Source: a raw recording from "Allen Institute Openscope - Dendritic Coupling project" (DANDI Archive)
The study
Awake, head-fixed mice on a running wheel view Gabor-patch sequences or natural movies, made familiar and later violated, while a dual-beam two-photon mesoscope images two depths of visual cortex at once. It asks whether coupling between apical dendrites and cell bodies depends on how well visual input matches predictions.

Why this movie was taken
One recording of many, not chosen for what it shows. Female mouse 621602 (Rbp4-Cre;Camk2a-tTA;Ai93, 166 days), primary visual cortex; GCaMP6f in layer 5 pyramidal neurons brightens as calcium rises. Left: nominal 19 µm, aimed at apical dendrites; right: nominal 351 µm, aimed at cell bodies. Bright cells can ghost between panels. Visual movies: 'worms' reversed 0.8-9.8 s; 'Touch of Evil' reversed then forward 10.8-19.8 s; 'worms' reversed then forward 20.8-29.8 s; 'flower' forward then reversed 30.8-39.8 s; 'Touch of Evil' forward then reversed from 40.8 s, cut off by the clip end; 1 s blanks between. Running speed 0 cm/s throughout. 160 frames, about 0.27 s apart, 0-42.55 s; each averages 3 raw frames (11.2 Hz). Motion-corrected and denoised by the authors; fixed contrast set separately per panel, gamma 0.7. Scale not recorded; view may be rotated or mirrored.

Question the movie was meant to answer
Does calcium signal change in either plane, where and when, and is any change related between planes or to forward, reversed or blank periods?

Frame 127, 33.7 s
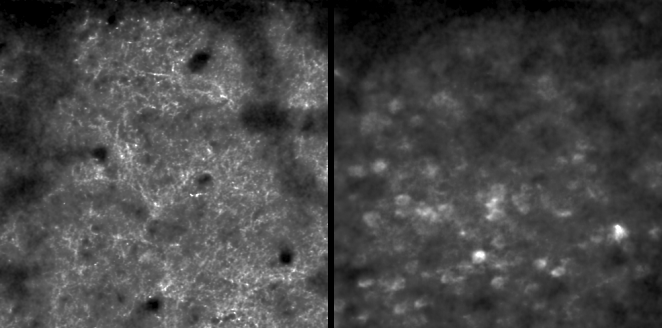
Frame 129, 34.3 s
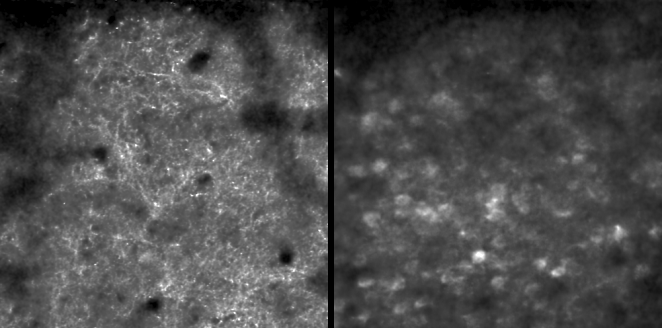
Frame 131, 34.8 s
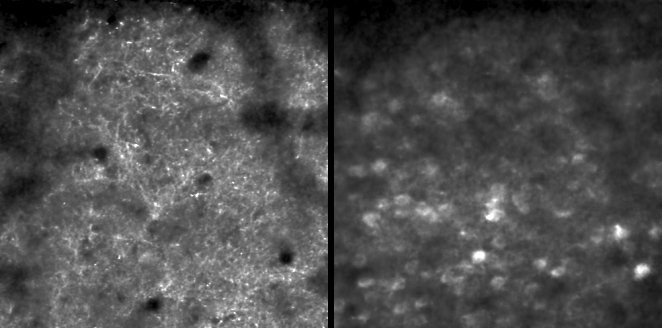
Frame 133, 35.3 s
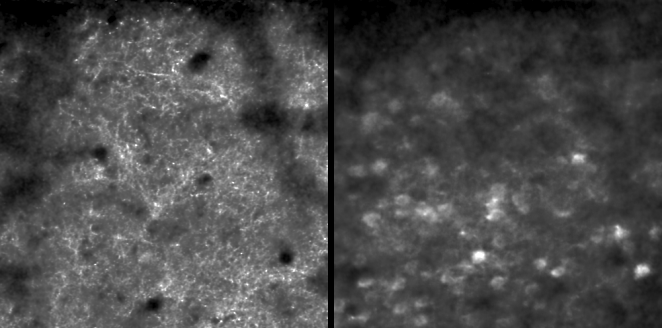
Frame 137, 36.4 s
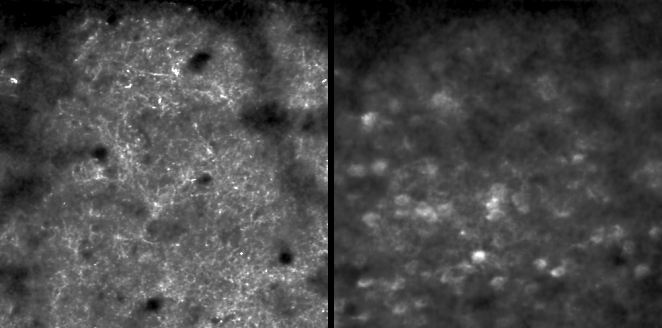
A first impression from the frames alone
One soma and one non-overlapping tuft segment rise together three times in 8 s. Seen: the pair brightens together near 33.4, 34.5-34.8 and 41.2 s, the segment fading first. The positions do not match, so a ghost between panels is unlikely. The notes give a trace correlation of 0.77, lower when shifted in time. Inference: this is the best candidate in the clip for a soma and tuft branch of one layer 5 cell. The second event rides on a network-wide rise, so it is weaker evidence. Two cells sharing input remain possible.

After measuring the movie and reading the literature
A cell body and a distant branch flash together
In one mouse, a deep nerve cell body and a small dendrite fragment near the brain surface brightened together on three of three occasions, and probably did so again two days later, so they may be parts of one cell, although nobody has traced the connection.

Tests that could not be run come first: no z-stack traces the branch, and the whole session and undenoised frames were unavailable. That soma and segment are one cell is therefore inferred.

What is seen is clear. One soma at (230,285) and one 15-px tuft segment at (196,197) are nearly flat for 32 s and then rise together three times, at about 33.4, 34.7 and 41.2 s. Three of three detected onsets match, the only such case among 12,178 separated pairs; about 5% of circular shifts gave any such pair. The first event involves no other detected deep cell; the second rides on a population rise, as the reader warned. Lateral motion, duplicated frames and same-position crosstalk do not explain it. Averaging and denoising limit timing to about one frame; the clip is about 1% of the session, so selection remains possible. Correlation alone would not convince: it is 0.71 overall, -0.43 in the quiet period, and other tuft sites match the soma better.

The strongest support is the same mouse two days later. Whole-plane registration predicts both positions, and the detector lists a pair there with three of four onsets matched. A targeted test finds a small soma rise at the fourth, and no other deep site fits all four as well. Against this, trace correlation is only 0.25 (p 0.10), one large soma event has no segment event, and local soma registration is weak. In the 167-day clip the segment is silent.

A second line is geometry. With this soma left out, tuft activity in the main movie lies to one side of co-active somata beyond 30 permutations. But the box was chosen on this movie, the map's peak is not significant, and the other sessions are borderline. Multi-event pairs exist in all three other mice, but from one or two somata each.

I put one shared neuron at about 80%, two cells sharing input at about 15%.

Coupling itself is expected: Francioni et al. paired 98.6% of dendritic events with somatic ones in this cell class. What might be new is amplitude. In 4 of 8 events of this one putative cell the segment dominates, and at 168 days the largest segment events accompany the smallest soma events. Kerlin et al. leave room for local amplitude modulation. Two partly co-active cells would give the same numbers, so this stays a lead with mechanism untested.

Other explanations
1. Two cells sharing input: about 15%. For: dense labelling, population-wide event 2, frame 8 soma event without segment at 168 d, low r there. Against: event 1 has no other detected participant, and the matched onsets recur at registered positions. Needs tracing to exclude.
2. Chance selection from many pairs: about 4%. For: 5% of shifts give at least one such pair. Against: the second session.
3. Crosstalk: under 1%. Positions 96 px apart; real ghosts sit at zero offset; no mirrored signal that explains it at 168 d.
4. Motion or focus: under 1%. Shifts 0.3 px at most, running speed 0, surround nearly flat. Axial motion was not measured directly.
5. Mixed deep signal (overlapping cell, or soma plus trunk), about 15% as a contributor and compatible with the main explanation. For: the event 3 footprint favours the upper edge. Against: NMF gives one component.

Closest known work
Nearest: PMC6974354 (Francioni 2019, opened). Same: awake V1 layer 5, soma, trunk and tuft calcium coupled; 98.6% of dendritic events paired with somatic ones, 60% of somatic events with dendritic ones; sibling tuft r 0.92. Different: sparse labelling, traced neurons, planes 170 um apart; small proximal events are the ones lost distally. Left as new: only a putative pairing in dense tissue by onset matching, and a possible reversed amplitude ranking in one putative cell.
PMC6821494 (Kerlin 2019, opened). Same: most dendritic transients coincide with global events, and local amplitude modulation during them is left open. Different: motor cortex; layer 5 tuft compared with trunk.
PMC10860604 (opened). Same research question; compartments from different neurons.
PMC10192216 (opened). Earlier OpenScope dataset; no dendrite-to-soma matching in the passages read.
PMC13537764 (opening of abstract only, not opened). Frontal layer 5 tuft versus soma encoding.
Beaulieu-Laroche 2019 (not opened; as cited). Strong soma-dendrite coupling in V1 layer 5.

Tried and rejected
Trace r as the test: single shared events give r above 0.85 between unrelated ROIs. The first detector missed the segment and picked a wrong neighbour; redone with a lower threshold. Local-only soma registration at 168 d gave a wrong site; whole-plane shifts used instead. The time-rolled null for the offset map was replaced by identity permutation, which is stricter and weakens the 167 d and 168 d results. The offset box in other mice is mixed: absent in one (other5), past the 95% level in one (other3), past the maximum in one (other2). Multi-event pairs in the other mice come from 1 or 2 somata each, mostly on the right of the field, which by itself favours leftward offsets; in one of them (other2) shifted data gave up to 6 such pairs against 10 found. My first draft counted 5 of 5 movies as repeats; that was wrong. Forward versus reversed playback was not tested: three events are too few.

